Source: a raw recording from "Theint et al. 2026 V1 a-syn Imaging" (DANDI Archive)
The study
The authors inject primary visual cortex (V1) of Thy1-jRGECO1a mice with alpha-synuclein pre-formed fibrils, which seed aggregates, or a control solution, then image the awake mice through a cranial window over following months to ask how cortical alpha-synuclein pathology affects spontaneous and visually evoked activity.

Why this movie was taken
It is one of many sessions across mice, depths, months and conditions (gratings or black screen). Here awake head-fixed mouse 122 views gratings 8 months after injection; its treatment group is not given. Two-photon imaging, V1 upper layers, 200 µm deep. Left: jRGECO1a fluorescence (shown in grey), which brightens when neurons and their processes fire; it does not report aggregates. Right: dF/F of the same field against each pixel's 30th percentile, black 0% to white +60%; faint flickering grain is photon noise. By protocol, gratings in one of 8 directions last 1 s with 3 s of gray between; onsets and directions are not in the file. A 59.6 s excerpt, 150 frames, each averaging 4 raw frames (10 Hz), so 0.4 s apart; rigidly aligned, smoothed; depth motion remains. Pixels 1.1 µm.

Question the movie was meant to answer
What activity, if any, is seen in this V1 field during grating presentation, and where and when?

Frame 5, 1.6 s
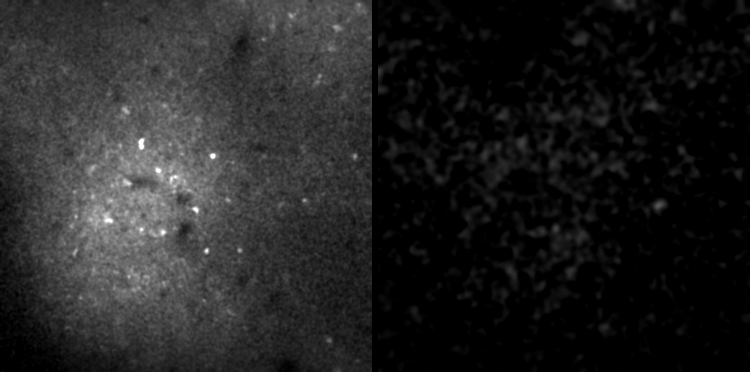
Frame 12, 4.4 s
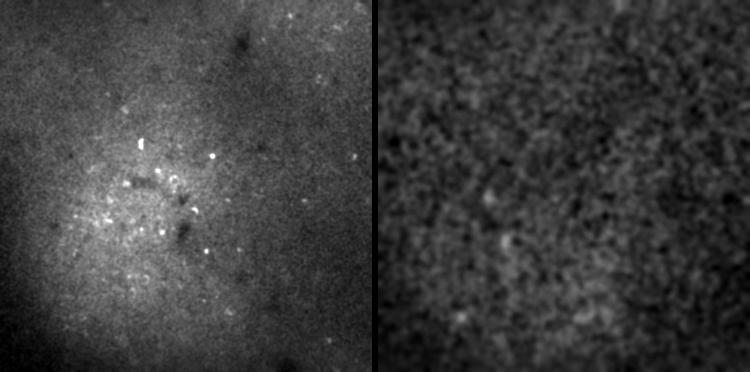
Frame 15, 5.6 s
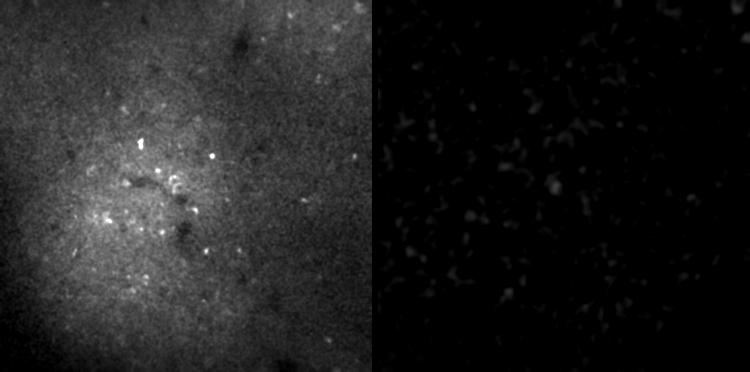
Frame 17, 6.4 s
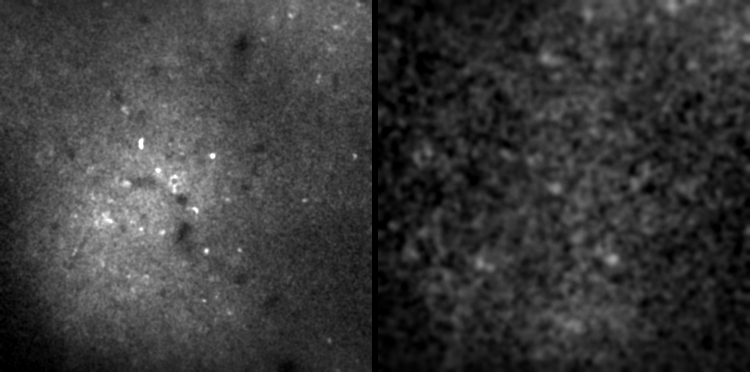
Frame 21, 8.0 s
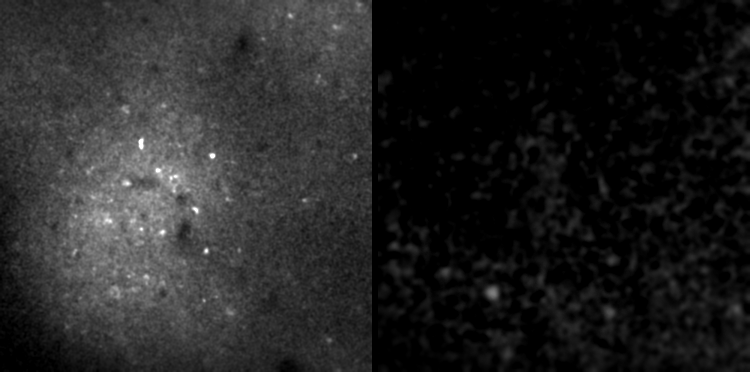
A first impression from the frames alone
The fall looks better locked to the 4 s cycle than the rise, so the grating may suppress the neuropil rather than excite it. Seen: many collapses land about 1.6 s into the excerpt's 4 s cycle (1.6, 5.6, 9.6, 13.6, 21.6, 37.6, 45.6, 53.6, 57.6 s), often in one frame and sometimes below baseline. The preceding rises start at varying times, sometimes a second or more early (from 20.4, 23.2 and 36.0 s). Because onset times are unknown, the sign of the response is unknown. Established: visual input can suppress or desynchronise ongoing cortical fluctuations in awake mice. Inference: if gratings begin near the collapse, the locked event is a pause in shared activity, and the 6.8 and 38.8 s group would fall near the end of a grating instead of about 2 s after a response. A grating-triggered movement is an alternative.

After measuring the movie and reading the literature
Locked neuropil drop probably follows a grating response
The field-wide glow in visual cortex does drop sharply on a 4-second clock, but indirect timing from recurring cell patterns, in few trials, suggests that the drop ends a grating-driven rise rather than being caused by the grating coming on.

The file has no grating onsets, so the test that would settle this cannot be run. What follows on cause is inference.

The observation holds. The field-wide neuropil glow is locked to 4 s (26% of variance, p=0.0002). Its steepest fall sits in one 0.4 s step in 9 of 14 cycles, while the steepest rise scatters. Locking repeats in 3 of 4 other gratings movies and not in the black-screen movie of the same mouse. The greater regularity of the fall repeats in only 2 of 4 and reverses in 2. A fixed waveform with ongoing fluctuations added comes close to it (pooled p=0.17), and binning helps: the response climbs over two frames and drops in one. So the fall being tidier does not show that the grating causes it.

Cells give an indirect clock. In 3 of 5 gratings movies, patterns of active cells recur best after 32 s, eight trials, as a fixed order of eight directions would give; not in darkness. In 2 of 5 this recurrence lies in the hump and not in the second after the collapse; in 1 of 5 (mouse 285) it lies in both but is stronger in the hump; 2 of 5 are silent. If gratings began near the collapse, direction-specific firing should not come before it. On the recording clock the hump fills roughly 0-1.3 s after multiples of 4 s in the four locked movies, so I read the collapse as the end of a grating response (65%). The falls are no faster than this indicator allows.

Several results go against this. Dropping a single trial pair removes significance in this movie (p=0.09) and in mouse 123 at 111 um (p=0.35); only 285 withstands every drop, and 285 also has slow recurrence. The hump-minus-dip contrast passes in darkness too (p=0.012), so I do not use it. The 6.8 and 38.8 s cells fire late, near 2.7 s, which suits the reader's timing. The windows were set after seeing the hump. I therefore leave about 12% for suppression at onset.

Movement remains a rival. Image similarity falls as the glow rises in all five gratings movies. Regressing it out keeps the locking but roughly halves the dip in 285 and in mouse 123 at 80 um. The dip below the gray level is significant in 1 of 5, so an active pause at grating offset is a possibility, no more.

Grating-driven neuropil excitation in V1 is known (PMC5519560). The source preprint could not be opened.

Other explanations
(a) Grating onset suppresses neuropil (reader), about 12%: needs onset near 1.0-1.5 s on the recording clock. Against: in 3 of 5 gratings movies the repeating patterns are already present before that, and in 2 of 5 they are absent in the second after it. For: 285 repeats in both windows; the 6.8/38.8 s group in main fires at about 2.7 s, which fits a grating beginning near 1.5 s; 2 of 5 movies are silent on it. (b) Active suppression after grating offset, compatible with the main account, about 12%: dip below late gray -3.3% p=0.005 in main, -3.1% p=0.12 in 285, -1.5% p=0.68, -1.4% p=0.36, -0.4% p=0.90 in the rest, so 1 of 5. (c) Stimulus-locked movement or depth shift, about 15%: similarity correlates with the signal in every gratings movie (-0.37 to -0.72), and regressing it cuts the dip in 285 from -3.4% to -1.9% and in 123 80 um from -2.0% to -1.0%; locking itself survives (285 25% to 22%; 123 80 um 14% to 13%). Similarity may itself fall simply because diffuse glow dilutes structure. No pupil, running or axial record. (d) Light leak or gain, under 3%. (e) Chance periodicity of ongoing fluctuations, about 4%: dark-screen falls are as large (-18.7% in one frame) but not locked at 4 s.

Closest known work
Nearest: PMC5519560 (opened in passages): gratings strongly and reliably drive neuropil in mouse V1 layer 2/3, awake included. Same: field-wide positive neuropil response to gratings. Differs: OGB/GCaMP6s; no comparison of rise and fall timing in the passages read. PMC6181368 (opened in passages): Thy1-jRGECO1a half-decay 110-180 ms after gratings, in somata. PMC4537103 (opened in passages): brief grating flash in awake mouse V1 gives an early and then a late orientation-selective response of about 2 s; a possible relative of the late 2.7-3.3 s cell group, but with 17-50 ms flashes. PMC8643497 (opened in passages): alpha-synuclein cortical calcium imaging; only neuropil correction found, no gratings. Searches for a post-grating neuropil dip found none. Left as new: at most the dip below gray, significant in 1 of 5 gratings movies.

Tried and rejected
Light leak, laser gain and lateral motion as causes. Label-free top-15 fall versus rise: same direction, not significant. Dip size versus hump size across cycles: -0.15 to 0.67, and 0.62 in darkness, uninformative. Hump-minus-dip pattern contrast: rejected as evidence because the black-screen control also passes it. A check stopped with an error part-way; the motion checks were run for the missing gratings movies in a check, but the black-screen motion line was cut off by the output limit, so that one is unread. Averaging and excerpting: 4-frame averaging makes every time uncertain by about 0.4 s, and 4 s is exactly 10 averaged frames, so a fall slightly jittered within one bin can look perfectly locked while a two-bin rise looks scattered; this can produce part of the asymmetry. It cannot produce the 4 s locking, which is absent in the equally processed black-screen movie. The excerpt is 15 cycles, giving only 7 trial pairs 32 s apart. The right-hand dF/F panel clips below baseline and was not used for the dip.

